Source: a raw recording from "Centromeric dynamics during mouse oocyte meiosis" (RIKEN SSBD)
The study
Confocal time-lapses of mouse oocytes in meiosis, on SUMO, PIAS ligases, Sgo2 and PP2A at centromeres, and on centromeric cohesion.

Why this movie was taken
It is one of a set of recordings of oocytes expressing tagged SUMO1, SUMO2 or SUMO3 in conjugatable (gg) form; this one is SUMO3, going by the folder and file names. It was not chosen for what it shows and may be uneventful. Left: fluorescence, a maximum projection of 10 planes 2.7 µm apart. Green is tagged SUMO3 ("NG" in the file name may be the tag, not confirmed); magenta is not named, probably H2B-mCherry (chromosomes). Right: transmitted light, middle plane only. Field 30 µm, 0.085 µm per pixel. 61 frames, about 10 min apart, 0 to 601 min; 26 are missing and black. The stage at the first frame is not recorded, and no treatment is stated. Whole-field jumps are probably re-centring. Images are smoothed, gamma 0.8, with fixed contrast per channel, so a weak channel may show mostly background; bleaching is uncorrected. Projection hides depth.

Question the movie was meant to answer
Where is tagged SUMO3 in the oocyte relative to the chromosomes, and does its distribution change over time? (Inferred from the record.)

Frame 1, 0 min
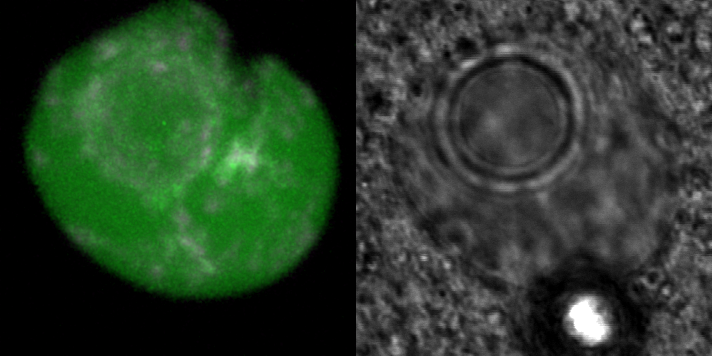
This is a fully grown mouse oocyte still in prophase I, with its nucleus, the germinal vesicle, intact; whether it is held in arrest or already resuming meiosis cannot be told from one frame. Tagged SUMO3 fills a nucleus about 26 µm across and stops sharply at its edge, while the surrounding granular cytoplasm is nearly dark, so the envelope is still keeping the nuclear pool in. Inside sits one large, smooth nucleolus about 10 µm wide. The probable H2B signal forms a diffuse, incomplete rim around it, plus strands and patches through the nucleoplasm: the chromatin is decondensed and partly gathered at the nucleolus, with no individual bivalents yet.

SUMO3 ending in an exposed diglycine can be joined to lysines on target proteins by the E2 enzyme Ubc9, often helped by PIAS ligases, and removed by SENP proteases. Most of the signal here is an even nucleoplasmic haze, which could be free SUMO3 or soluble conjugates. It is brighter where it overlaps a dense chromatin patch beside the nucleolus, perhaps a cluster of pericentromeric heterochromatin, where endogenous SUMO is also found in mouse oocytes [PMC9194678], and in a few tiny foci, although projection could stack separate structures.

If meiosis resumes, envelope breakdown should release the soluble pool and reveal which SUMO3 stays bound to condensing chromosomes, especially at centromeres.

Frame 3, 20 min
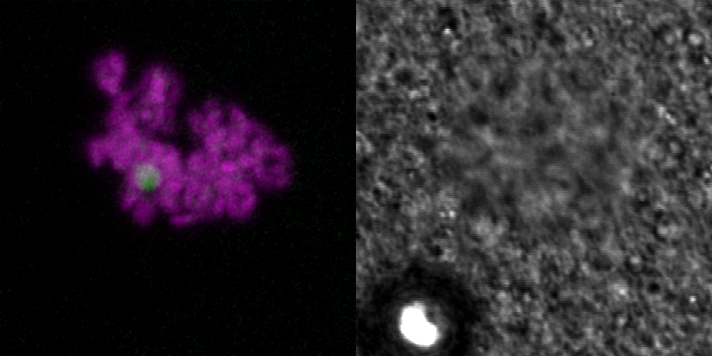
The oocyte has resumed meiosis and broken down its germinal vesicle, and its condensing chromosomes have kept a coat of SUMO3. The nuclear boundary and nucleolus are gone, and granular cytoplasm now surrounds and invades the former nuclear area. In mouse oocytes, Cdk1-cyclin B drives this by phosphorylating lamins and nuclear pore proteins; with the 10 min frame missing, the order of events is unresolved.

The SUMO3 haze has vanished, so most of that pool was soluble or released at breakdown. Spilling from a 26 µm nucleus into an oocyte typically about 80 µm across would dilute it roughly 30-fold, enough to look dark without degradation.

The chromatin has condensed into lumpy, partly looped chromosomes in a cluster about 17 µm wide. A weak but clear SUMO3 signal follows the whole cluster over an almost black cytoplasm, so part of the pool is probably bound to chromosomal proteins, covalently or not. Endogenous SUMO2/3 likewise gathers on chromatin after breakdown [PMC11496499]. The coat is patchy rather than a set of centromeric foci. Far brighter is one body about 2 µm across, partly overlapping chromosomes, probably a nucleolar or nuclear-body remnant or one heterochromatin cluster.

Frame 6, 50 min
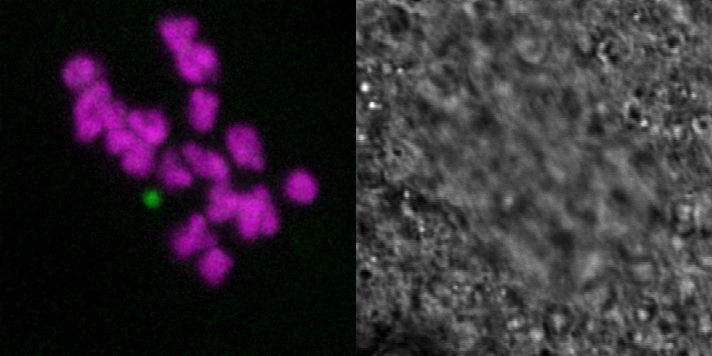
The oocyte is in early prometaphase I: its chromatin has compacted and resolved into separate bivalents, which are beginning to lose their SUMO3. The chromosomes are still joined in thick strands at 40 min, but by 50 min many are smooth, stubby bodies with clear gaps, spread over about 23 µm. Condensin and topoisomerase II probably drive the resolution, and growing microtubules the spreading, as in other mouse oocytes. Around them, a smooth zone free of coarse granules has become clearer, perhaps where the spindle is assembling, although tubulin is unlabelled.

SUMO3 still covers the chromosomes evenly at 40 min, but by 50 min it has fallen by roughly a third while H2B has not. Deconjugation by SENP proteases or exchange with the diluted cytoplasmic pool could do this. The coat spreads over whole bivalents, with no distinct centromeric foci.

The SUMO3 body persists but has left the chromosomes: it sits at the cluster's edge by 40 min and about 1 µm clear by 50 min. Projection can fake overlap but not this gap, and the body carries no H2B signal, so a heterochromatin cluster now looks unlikely. A nuclear-body or nucleolar remnant, or a SUMO-rich aggregate, fits better.

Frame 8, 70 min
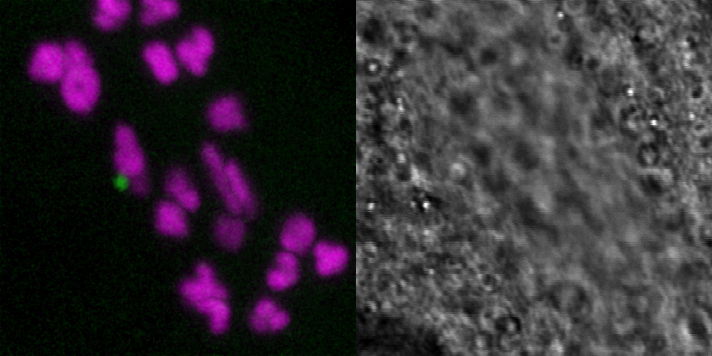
The bivalents are dispersing and separating further, as expected while a large, still immature spindle grows among them, and their SUMO3 coat is nearly gone. They now span at least 30 µm, up from 23 µm, some reaching the field edge, and most stand apart as compact, lobed bodies. The granule-free zone has lengthened along the same axis, so organelles are probably being excluded by a growing microtubule mass. In other mouse oocytes, microtubules and the chromokinesin Kid push chromosomes outward over such a mass, and stable end-on kinetochore attachments come later. Two neighbouring bodies in the middle are drawn out to roughly 6 µm, parallel to the long axis, perhaps bivalents under early pulling, though a changed viewing angle could also lengthen them.

Only faint, patchy SUMO3 remains on the bivalents, less than half the level at 50 min. The SUMO3 body keeps most of its peak brightness over the same 20 minutes, so bleaching alone does not explain the loss; the chromosomes are probably shedding or deconjugating SUMO3.

The body now meets the end of one elongated bivalent, so its separation at 50 min was not lasting. This may be chance overlap in projection rather than binding. It looks slightly smaller, perhaps by dissolving or by a focus change. No set of centromeric SUMO3 foci stands out.

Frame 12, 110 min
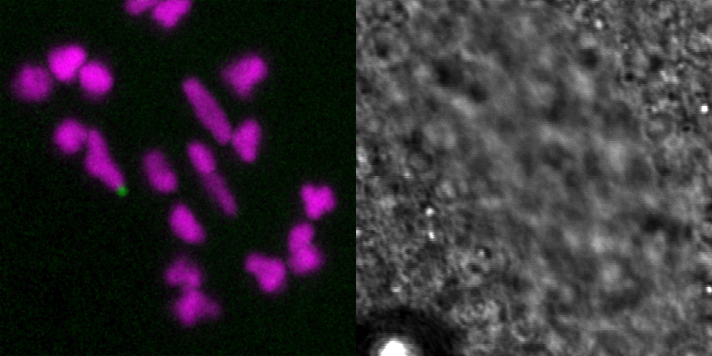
The oocyte is still in prometaphase I, with bivalents being stretched but not yet gathered into a metaphase plate, and their SUMO3 coat has now dropped to near background. They remain scattered across nearly the whole field, while two or three near the middle are slender bodies about 5.5 to 6.5 µm long, roughly parallel to each other and to the granule-poor zone. That shared alignment, again seen after 40 min, favours pulling along a developing spindle over a chance viewing angle, although one of these bodies could be two overlapping bivalents. Outer bivalents stay compact and lobed, so tension is probably uneven.

The coat that was still faintly visible at 70 min can no longer be seen, although H2B is as strong as before, so SUMO3 has left or been deconjugated from the chromosomes rather than the chromosomes leaving focus.

The SUMO3 body now caps the tapered tip of an elongated bivalent, probably the one it touched at 70 min, making chance overlap less likely. Mouse chromosomes are telocentric, so a stretched tip is plausibly centromeric; a nucleolar remnant held at centromere-near rDNA is one possibility. It has shrunk to about 1 µm or less, through dissolution, bleaching or focus. Other tips lack visible SUMO3, so this is not a general centromeric pattern.

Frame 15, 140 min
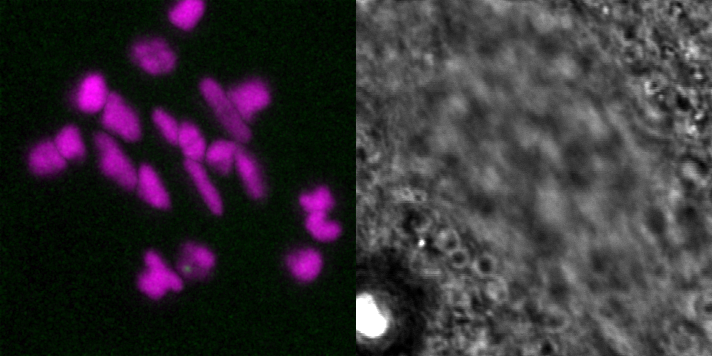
The bivalents are coming under shared tension in the middle of the growing spindle. About seven or eight central ones are now elongated and roughly parallel, up from a few at 110 min, and the longest are still about 5 to 6 µm. They lie side by side in a loose band, probably an early step toward congression. The granule-poor zone has become broader and better bounded along the same axis, consistent with a consolidating spindle. Several bivalents remain outside the band, more compact or lobed, so this is still prometaphase I.

The SUMO3 body is now a faint dot about 0.7 µm wide, overlapping a rounded, dim bivalent at the cluster's margin. If it is the same body, either its earlier partner moved and changed shape, or the body separated and now overlaps another; either way, stable attachment to a stretched tip is less certain than I suggested. Its fading may be dissolution, bleaching or defocus. The stretched bivalents still lack paired SUMO3 foci at their ends.

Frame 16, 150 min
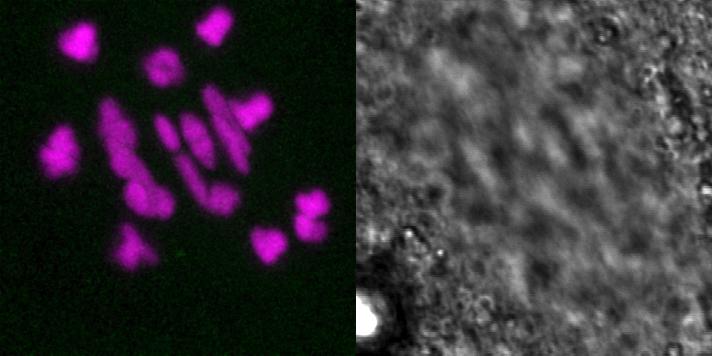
The central bivalents are still under tension and still changing places, so the oocyte remains in prometaphase I. Several lie parallel, and a few have shifted by micrometres in 10 minutes, as expected if kinetochore attachments are still forming and being corrected. The longest body spans about 8 µm, but a lengthwise seam suggests two overlapping bivalents, so I would not read it as extra stretch. The granule-poor zone now shows streaks along the same axis, probably the bivalents themselves and perhaps spindle fibres. Compact, lobed bivalents still surround the group, with no clear net congression.

The SUMO3 body has faded almost to background and, if this is the same dot, lies about 2 µm from any chromosome. Its rounded neighbour has moved away without it, so the 140 min overlap was transient or a projection effect. This further weakens my 110 min idea of a body held at a centromere; a free remnant fits better. The bivalents still show no SUMO3 foci.

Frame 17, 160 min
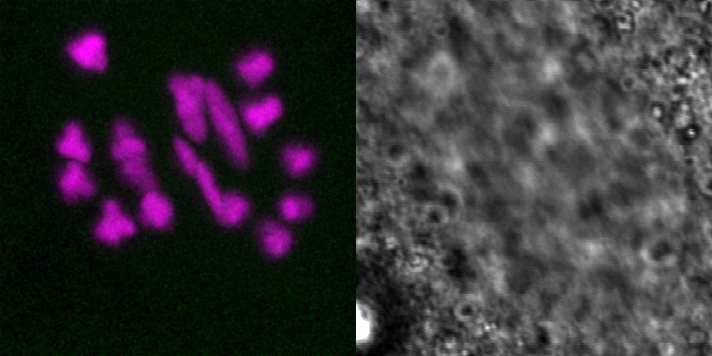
The oocyte is still in prometaphase I, but its bivalents may be starting to gather. One compact bivalent beyond the central group is no longer isolated. It may have joined the stretched pair now lying near its former place, and another outlier lies closer to the rest. The whole set spans about 19 µm along the stretch axis, down from 22, and is slightly narrower too. With one interval and some drift, this is only a hint of congression. Four or five central bivalents remain slender and parallel, so tension persists, while compact ones flank them on both sides. That resembles the prometaphase belt described in other mouse oocytes, where chromosomes ring the early spindle.

Where one lobed body lay at the flank, two now touch end to end. They are probably two bivalents no longer overlapping, rather than homologues separating this early.

The SUMO3 body is no longer detectable, through dissolution, bleaching or leaving the imaged depth. No SUMO3 has appeared on the bivalents, including their stretched tips.

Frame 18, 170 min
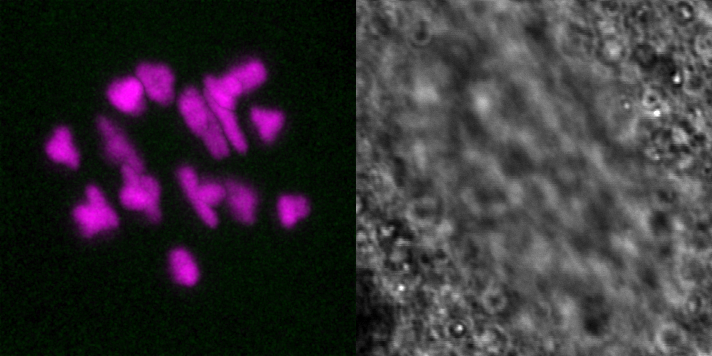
The bivalents are being drawn into a shorter, broader arrangement, which strengthens the hint of congression. Along their shared stretch axis, the outermost bivalent centres now lie about 15 µm apart, against about 21 µm at 160 min measured the same way, while the width across that axis stays near 17 µm. My earlier 19 µm came from a poorly aligned measure. One isolated compact bivalent seems to have been replaced by a touching pair nearer the group, although another now lies alone on the opposite side, so the gathering is uneven.

Alignment is still incomplete. Several bivalents remain slender and parallel, but one thick body lies across the axis, probably not yet stably bioriented. Another slender body has a side lobe, either chiasma-linked arms or an overlapping neighbour.

The granule-poor zone now carries clearer parallel streaks that extend beyond the chromosomes, favouring spindle fibres over bivalents as their source.

SUMO3 remains undetectable on the bivalents.

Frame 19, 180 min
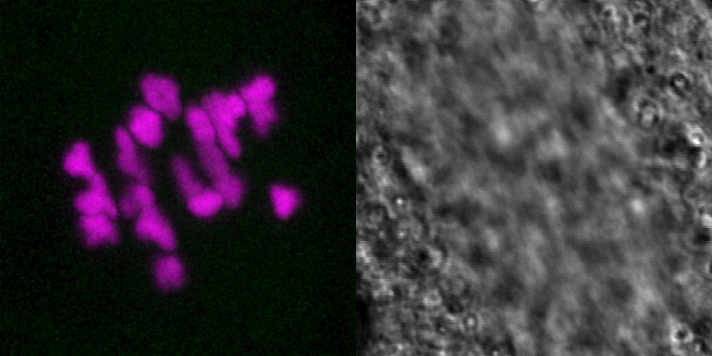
The bivalents are lining up side by side along the spindle's axis and are still gathering toward its middle. Their outermost centres now span about 13.5 µm along that axis, from 15 µm at 170 min, and still about 17 µm across it. The few outliers therefore came in only a little, but the set as a whole drew together by about a fifth along the axis, much as in the previous 10 minutes. Compact bodies still lie outside the main group, so the oocyte remains in prometaphase I.

The thick body that lay across the axis is no longer distinct. Its outer part now seems to form an axis-directed pair with a formerly isolated neighbour, perhaps through turning as kinetochore attachments are corrected. On the opposite flank, three bodies now form a column. Two compact bivalents still lie beyond the main group.

The side lobe on one slender bivalent now sits at its end, favouring an overlapping neighbour over chiasma-linked arms. The nearly 9 µm body is probably several bivalents end to end.

The streaks are less distinct, so my spindle-fibre reading is less secure. The bivalents still show no SUMO3 foci.

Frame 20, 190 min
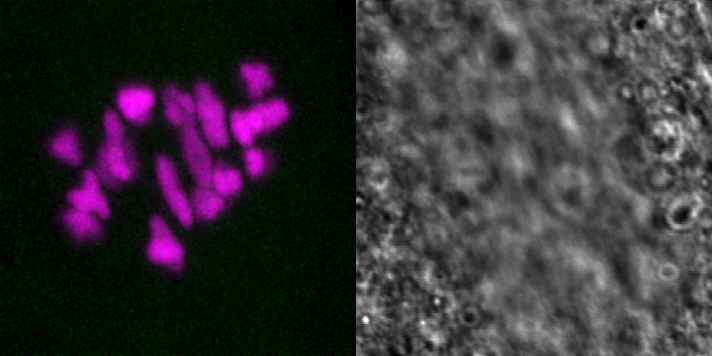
The bivalents are still gathering toward the spindle's middle, into an arrangement increasingly short along its axis and wide across it. Their outermost centres now span about 12 µm along the axis, from 13.5 µm at 180 min, and roughly 18 µm across it. The lone compact bivalent at one flank is gone from its place, and one now sits several micrometres nearer the group; if it is the same one, it is probably congressing. Another, trailing along the axis, has been replaced by a closer, tapered body that may contain two bivalents.

Biorientation remains incomplete. A slender bivalent about 6 µm long now lies clear of its neighbours along the axis, evidence of sustained tension on a single bivalent. At one flank, however, a thick arm lies across the axis where a more axial pair stood, perhaps a bivalent turning during attachment correction. On the opposite flank, one member of the column has separated.

SUMO3 stays undetectable on the bivalents, including the cleanly exposed stretched tips.

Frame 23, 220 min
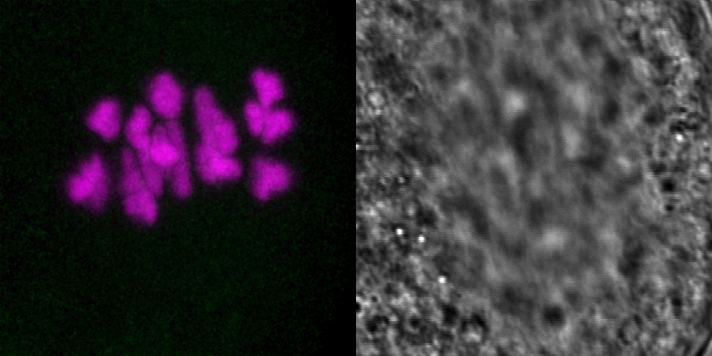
The bivalents have drawn into a shorter band, continuing congression, although the oocyte is still in prometaphase I. Their outermost centres now span about 9 µm along the stretch axis, down from 12 µm at 190 min, and about 16.5 µm across it. The compact bivalent that trailed along the axis no longer stands alone. With two frames missing, individual paths cannot be followed.

Several slender bivalents now lie close and parallel in the middle, up to about 6.5 µm long, so tension persists as they align. Their shared axis has turned by roughly 10 to 15°, probably because the spindle or the whole oocyte rotated. The thick arm across the axis has gone, and that flank now holds a three-lobed cluster, perhaps bivalents still correcting their attachments. A compact body overlapping the slender group may lie at another depth.

The granule-poor zone extends several micrometres beyond the bivalents, consistent with spindle on that side. SUMO3 remains undetectable on the bivalents.

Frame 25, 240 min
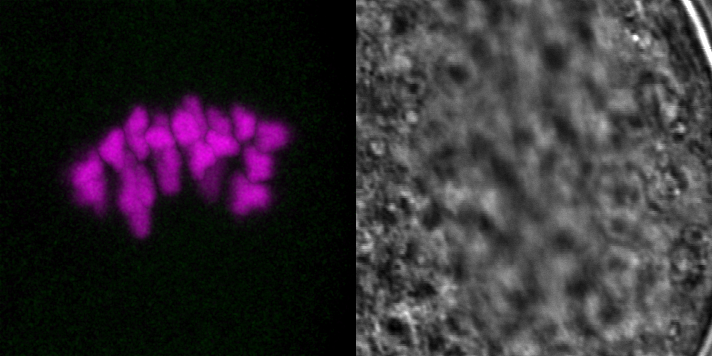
The bivalents have closed up into a nearly continuous curved band, approaching a metaphase I plate, though alignment is still incomplete. Their outermost centres now lie about 7.5 µm apart along the stretch axis, from 9 µm at 220 min, while the width across it stays near 16 µm. Many now touch side by side, and the formerly separate upper bivalent and three-lobed flank cluster are no longer distinct, probably through continued congression. With a frame missing, I cannot trace their paths.

The band bows toward one side of the spindle axis. It may be a bent plate with some bivalents lagging, or a ring of chromosomes seen obliquely. Several slender bivalents still extend along the axis, so tension persists; the longest, about 7 µm, probably includes overlap. At one flank, an irregular body remains off the main line, perhaps still adjusting its attachments.

SUMO3 remains undetectable on the bivalents, so gathering has brought no visible centromeric enrichment.

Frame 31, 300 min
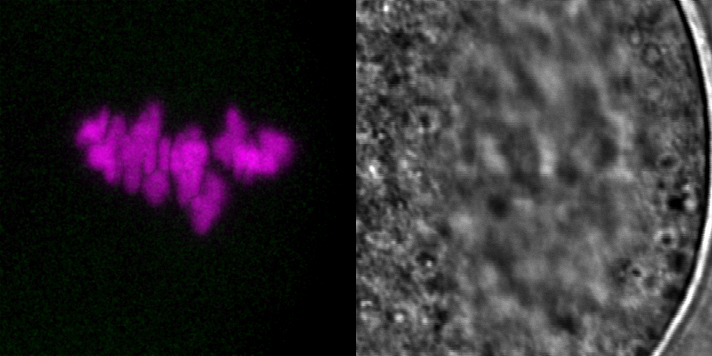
The oocyte has straightened its band of bivalents into a near-metaphase I plate, but one part has since slipped out of line. The arc was an oblique, staggered row at 250 to 260 min, then levelled by 280 min into a row of slender, parallel bivalents, with outermost centres about 5.5 to 6 µm apart along the axis, from 7.5 µm at 240 min. As their long axes turned much less than the row did, lagging bivalents probably moved relative to the others, with some tilting of the spindle. One uniformly thin body, about 7.5 µm long at 280 min, suggests strong tension on a single bivalent.

By 300 min a tapered body protrudes several micrometres off the plate, beside a gap. With 290 min missing, it could be a bivalent still correcting its attachments or one briefly displaced between opposing pulls. No homologues have clearly separated. The granule-poor zone lies on both sides of the plate, as a bipolar spindle would predict.

SUMO3 remains undetectable on the bivalents.

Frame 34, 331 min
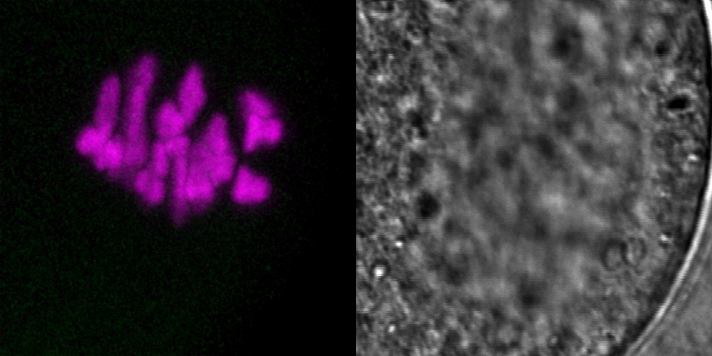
The oocyte has lost its tidy row of bivalents, so the near-metaphase plate was not stable and alignment remains incomplete. The chromosome set now extends about 14.5 µm along the stretch axis, up from 11.5 µm at 300 min, and remains about 17 µm wide. Slender bivalents are staggered on both sides of the former row, with compact, lobed ones at one flank.

Tilting of the plate in projection could contribute, but would tend to foreshorten the bivalents, and many remain long and parallel. Probably unequal pulling or attachment correction has displaced some. The longest body, nearly 10 µm, has internal seams and may be overlapping bivalents.

Two compact bodies separate at the flank where a joined cluster stood, but the whole set does not divide into two masses, so this is not clear anaphase I. With intervening frames missing, paths are untraceable. The granule-poor zone persists, consistent with an intact spindle. SUMO3 remains undetectable on the bivalents.

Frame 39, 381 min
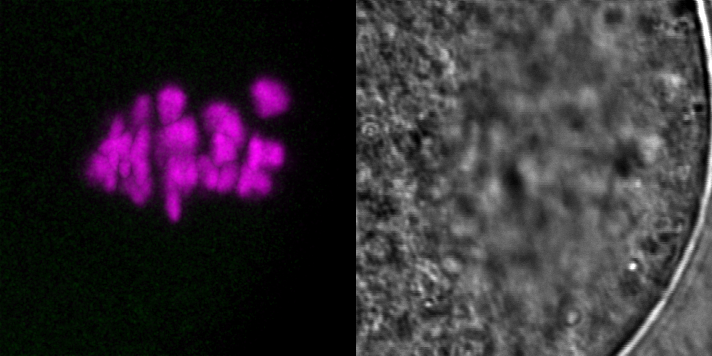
The oocyte partly regathered its bivalents, then let them loosen again, so it still cannot hold a stable plate, and I see no sign of anaphase I at 381 min. The chromosome set shortened along the stretch axis from about 14 µm at 331 min to 11 µm at 361 min, about half of that in the first 10 minutes, then lengthened to about 12 µm by 381 min, while its width stayed near 17 µm. This favours a plate being repeatedly adjusted over one steadily falling apart.

The flank bivalents re-sorted. One compact body, about 3 µm wide, left the upper end of its cluster and now lies clear of it, while the remaining lobed body drew up against its lower neighbour. The separated body is probably a bivalent still correcting its attachments, though a univalent cannot be excluded. In the middle, fewer bodies are long and slender. Tension may have eased, or the spindle may have tilted. One thin tip still protrudes along the axis, so some bivalents probably remain stretched.

The granule-poor zone persists, and SUMO3 cannot yet be made out on the chromosomes by eye.

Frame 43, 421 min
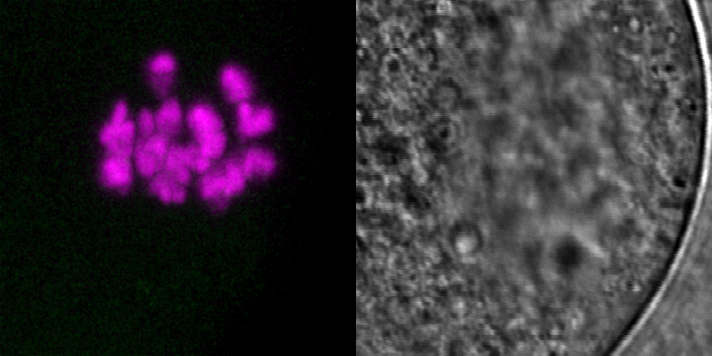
The oocyte is still reshuffling its bivalents, and the plate has loosened again instead of dividing, while SUMO3 starts to return to the chromosomes. Over 40 minutes the chromosome set lengthened gradually along the spindle axis, from about 12 to 13.5 µm, and narrowed from about 17 to 15 µm.

One thin bivalent protruded from one side until 401 min, then shrank to a blunt tip by 411 min and was gone by 421 min, so it probably lost tension, was drawn in or tilted. On the opposite side a compact body narrowed at its link to the group by 411 min, then stood about 1 µm or more clear, with a faint tail pointing back. It could be a bivalent pulled toward one pole or a homologue separating early. The body isolated at the flank at 381 min now repeatedly touches its angular neighbour, so it was not lost from the spindle.

Few bivalents remain slender, so tension seems uneven. Without two separating masses, anaphase I onset is not established.

The SUMO3 signal over the chromosomes nearly doubled in this interval, rising at every step while the cytoplasm changed little. It is still very weak and patchy, but bleaching could only lower it, so the bivalents are probably gaining SUMO3 before they divide.

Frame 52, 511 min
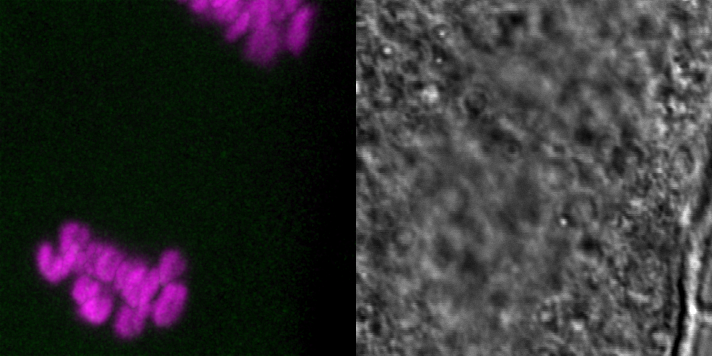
The oocyte has completed the homologue-separating step of anaphase I, sometime between 471 and 511 min, with SUMO3 back on its chromosomes before they parted. Until 471 min its bivalents stayed in one group 13 to 14 µm long, still exchanging places. The compact body that stood clear at 421 min was touching the group again by 441 min, which favours attachment correction over the early homologue separation I raised.

By 511 min there are two chromosome sets with a clear gap of roughly 17 µm and no visible laggards, although the onset and speed are lost in missing frames. Probably APC/C activated separase, which cleaved arm cohesin while Sgo2-PP2A protected it at centromeres, so each short body should be a sister pair. Both sets stay condensed, as expected in mouse oocytes, which enter meiosis II without rebuilding a nucleus. One set is cut off by the field edge, so equal segregation cannot be checked, and polar body extrusion is not established.

Between 421 and 471 min SUMO3 on the bivalents roughly doubled, in uneven patches along them, and it is stronger still on the separated sets, with none concentrated between them. Endogenous SUMO2/3 is also on chromosomes, not the midzone, in anaphase I oocytes [PMC11496499]. Without a centromere marker the brighter patches cannot be assigned to centromeres.

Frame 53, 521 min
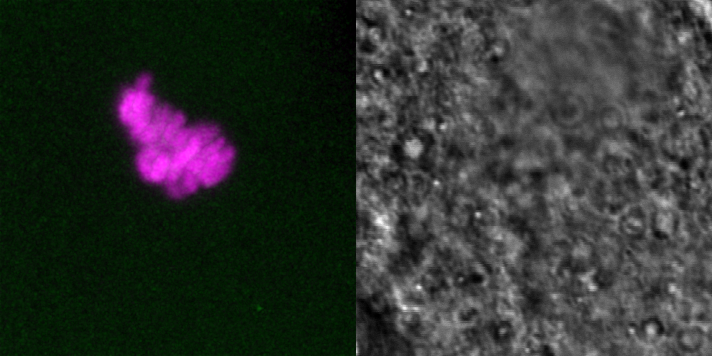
The oocyte's separated chromosomes are now bunching together, as expected between anaphase I and meiosis II, and SUMO3 covers the bunched mass. The distinct stubby bodies and gaps seen in the fully visible set at 511 min have given way to a nearly continuous, still-condensed mass about 12 µm long, with a short projection at one end. Chromosomes are probably drawing together as the anaphase spindle is remodelled, although a turned view in projection could also close the gaps. No nucleus has re-formed around them.

The field has been re-centred, so the partner set's absence means only that it lies outside. This is probably the set that was fully visible before, since a granule-poor zone flanks it on the side where its partner lay, possibly the spindle midzone. Granular cytoplasm surrounds the rest, favouring the oocyte's retained set, but polar body extrusion remains unproven.

SUMO3 over the chromosomes has more than doubled in 10 minutes, while H2B rose only by about a quarter, so stacking of chromosomes in projection explains only part of it; more SUMO3 is probably being bound or conjugated. It spreads across the mass with several brighter patches instead of discrete paired foci. The cytoplasmic haze is rising too, perhaps as more tagged SUMO3 is made.

